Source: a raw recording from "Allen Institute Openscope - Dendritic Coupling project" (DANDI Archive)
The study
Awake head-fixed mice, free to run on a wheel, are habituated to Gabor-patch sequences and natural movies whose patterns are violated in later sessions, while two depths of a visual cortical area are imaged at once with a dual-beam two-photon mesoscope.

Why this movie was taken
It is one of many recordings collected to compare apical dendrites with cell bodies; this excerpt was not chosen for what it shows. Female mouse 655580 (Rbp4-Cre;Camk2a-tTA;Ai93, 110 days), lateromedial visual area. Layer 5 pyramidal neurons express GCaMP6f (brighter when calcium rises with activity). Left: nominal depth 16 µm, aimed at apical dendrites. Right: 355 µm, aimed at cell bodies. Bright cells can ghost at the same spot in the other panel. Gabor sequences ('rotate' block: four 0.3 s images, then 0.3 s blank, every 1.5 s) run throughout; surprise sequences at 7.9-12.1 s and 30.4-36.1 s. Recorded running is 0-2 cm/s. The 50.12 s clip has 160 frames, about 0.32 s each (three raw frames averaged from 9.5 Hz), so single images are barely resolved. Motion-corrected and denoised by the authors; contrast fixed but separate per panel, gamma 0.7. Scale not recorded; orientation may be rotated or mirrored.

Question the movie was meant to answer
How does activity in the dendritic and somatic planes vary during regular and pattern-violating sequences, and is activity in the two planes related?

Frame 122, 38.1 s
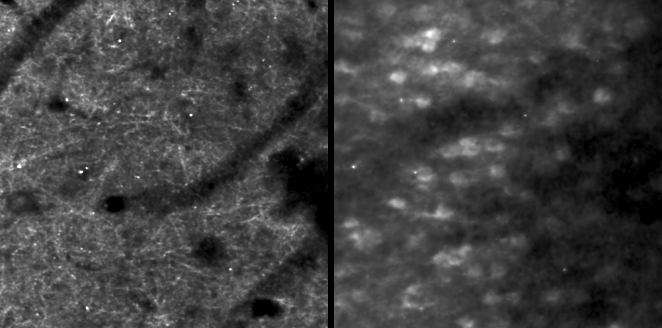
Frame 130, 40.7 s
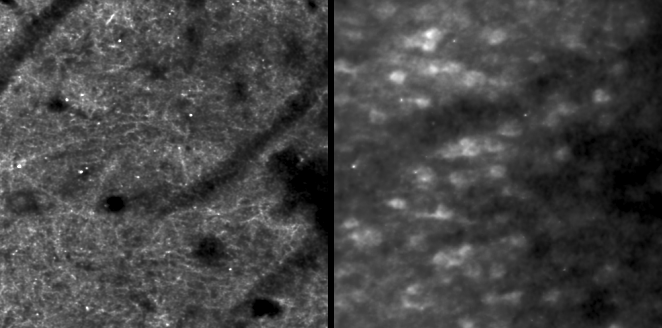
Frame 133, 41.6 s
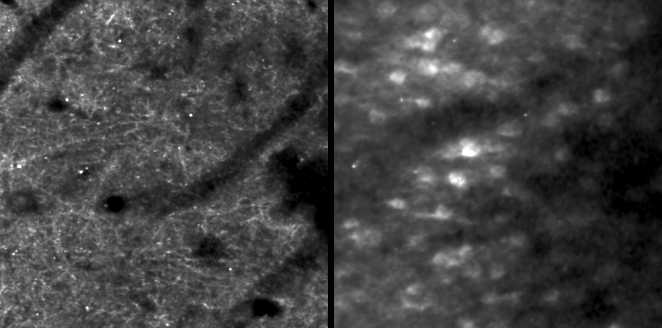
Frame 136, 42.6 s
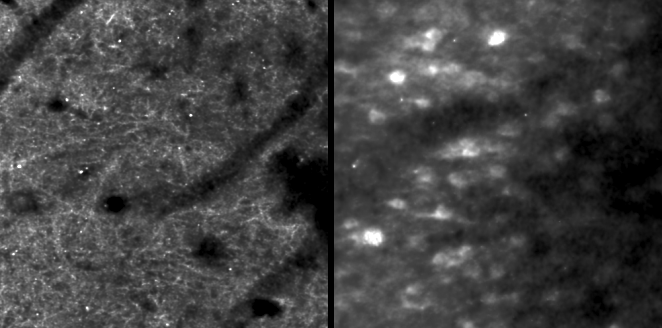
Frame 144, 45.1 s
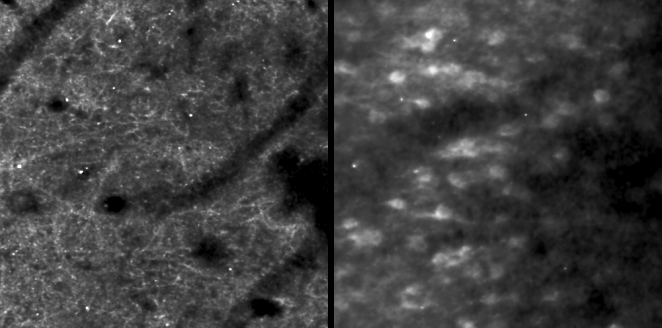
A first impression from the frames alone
A partly overlapping set of layer 5 somata is active in the two epochs when the mouse moves. Seen: in the opening seconds (running about 2 cm/s) the large lower soma starts bright and fades, the lower edge of the shadowed cluster peaks at 1.3 s with a smaller rise in the cell below it, and a round cluster soma flares at 1.9 s. At 41.6-42.9 s (about 1 cm/s) the cluster's lower member and the cell below it jump together, the large lower soma flares, and another part of the cluster brightens. The large lower soma shows no comparable flare in between. The notes treat the late run as general dense firing; the recurrence of these members suggests a movement- or arousal-linked subset. The order differs, and some members (cell below the cluster, cluster) also fire while the mouse is still, so membership is not exclusive. Known: locomotion raises layer 5 activity. Inference: a recurring state-related ensemble; chance is possible with two epochs.

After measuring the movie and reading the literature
Movement-linked brain cell group is not shown
Two of 37 active deep brain cells light up in both short moments when the mouse shifts slightly, about what two busy moments would share by chance, and on another day these cells fired no more selectively during running than their neighbours did.

First, the limits. The claim needs a test of whether these cells fire together at many small movements. Wheel onsets, pupil, face and the full session were not available. The tests that could be run came out without support, and all have low power.

What is seen. The first reader saw the pixels correctly. In the opening seconds the large lower soma starts bright and fades, the lower edge of the shadowed cluster peaks at 1.3 s with a small rise in the cell below, and a round cluster soma peaks at 1.9 s. At 41.6-42.9 s the cluster's lower member and the cell below jump together, then the large soma flares to over twice its opening level, and another part of the cluster brightens. The large soma has no comparable flare between. Motion is at most 0.25 px, and no ghost was found at the spots checked.

What it means. Of 37 active cells, seven are active in each movement bin and two in both. Chance gives this or more 40% of the time given those counts, or 24% when each cell's and bin's activity is kept; a looser threshold gives three shared, P = 0.14. Nulls ignoring busyness give P near 0.005, which I read as both bins being busy. Part of the early busyness comes from where the excerpt was cut: without frame 1, three early cells remain, one shared.

The cluster's lower edge and the cell below also fire in bins at 0 cm/s. In a still recording the cell below fires three times.

In a recording with running to 20 cm/s, 8 of 10 events of the named cells fall in running bins, against 57 of 68 for other cells; the large soma has no event, and co-activity is not above chance (P = 0.18 and 0.49). Against my reading, all four named cells correlate weakly positively with running (r = 0.13-0.29), and their mean exceeds all 19 time shifts, though the comparison with other cells gives P = 0.064. That movie used other stimuli.

A general rise with movement or arousal is possible (inference) and would be ordinary: the nearest opened paper, PMC8967903, reports diverse running tuning in visual areas including LM and the Rbp4 line; V1 increases are in PMC11281783 and PMC6974354. The record does not discuss this and I found no paper for the dataset.

Conclusion: the flares are real; a recurring movement ensemble is not supported. I leave about 7% for a small twitch-linked subset. Cause and mechanism are untested.

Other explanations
Not mutually exclusive with the best explanation, so the figures do not sum to 100%.
1. General movement- or arousal-related rise in layer 5 activity without a fixed subset, as the reason the bins are busy. About 40%. For: 7 active cells in each of the two bins against 0-5 in the others; late bin P = 0.02 by independent shifts, uncorrected for being picked; frame mean correlates with running at r = 0.47 in the running movie; literature in checks. Against: the early count falls from 7 to 3 without frame 1; in the running movie active-cell count against running gives r = 0.26, exceeded by 2 of 19 shifts, and the median per-cell r is 0.01.
2. A specific recurring movement- or arousal-linked ensemble (first reader). About 8%. For: the large soma's two large episodes lie in these bins; the weak positive correlations in a check. Against: overlap near chance, no significant co-activity, no selective firing during running, firing at rest by two of the cells.
3. A visually driven burst. About 15%. For: Gabors run throughout. Against: they repeat every 1.5 s but the flares do not; both windows are regular sequences. Exact image identity was not available, so this is untested.
4. Motion, focus or ghosting. Under 3%. Against: checks.
5. Processing and excerpting. Three-frame averaging (0.32 s) and authors' denoising limit order and size of events but would not create soma-shaped transients lasting several frames (inference). Mixing among touching cluster cells can add small values. Cutting the excerpt here did affect the early count, since signals under way at frame 1 look like firing within the window; 2.5 s running means prevent alignment to onset.

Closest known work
Nearest opened: PMC8967903 (passages). Allen data including LM (VISl) and Rbp4 layer 5; diverse running tuning of single neurons, similar results with pupil. Same area, driver line and calcium imaging; differs in using mice that ran for at least a quarter of the time with maxima of at least 15 cm/s, and in measuring speed tuning, not recurrence across small movements.
- PMC11281783 (opened, passages): locomotion onset raises V1 activity; acetylcholine boosts layer 5 responsiveness and underlies locomotion-linked decorrelation. Differs: onset averages, no ensemble identity.
- PMC6974354 (opened, passages): V1 layer 5; locomotion raises activity without changing soma-dendrite coupling.
- PMC10860604 and PMC10192216 (opened, passages): sister paradigm; running is a control variable.
- PMC8376248 (abstract only): recurring layer 2/3 ensembles in visual cortex over weeks. Differs in layer; abstract opening not tied to running.
- PMC13326863 (abstract only): whisking with small body twitches and auditory cortex activity. Differs in area.
What would be left as new is a fixed LM layer 5 subset recruited by near-zero-speed movements; this movie does not show it.

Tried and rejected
- Independent and common shift nulls, P = 0.003-0.04 across windows and thresholds: not taken as evidence for a specific subset because they do not hold fixed how many cells are active in each window.
- Wider windows (frames 1-10 and 129-142) share 2-3 cells, hypergeometric P = 0.62-0.69.
- Looser threshold and dropping frame 1: no significant excess under the margin-preserving null.
- Ghosting and residual motion: nothing found at the spots and times checked.
- Positive case: (66,204) and (164,38) reach r = 0.60 and 0.57 with running in the running movie, so the measure can find running-linked traces; each rests on few transients.
- The large soma's r = 0.41, highest of 20 shifts, not taken as support: the change is at most 15 raw units, with no detected event, and r is 0.25 with a slightly different ROI placement.
- Added on review: rank-sum, event timing and co-activity tests. Mean r of the named cells exceeds all 19 shifts, against my reading; event timing and co-activity do not support the ensemble.
- Not testable here: pupil, face, wheel onsets, the full session.

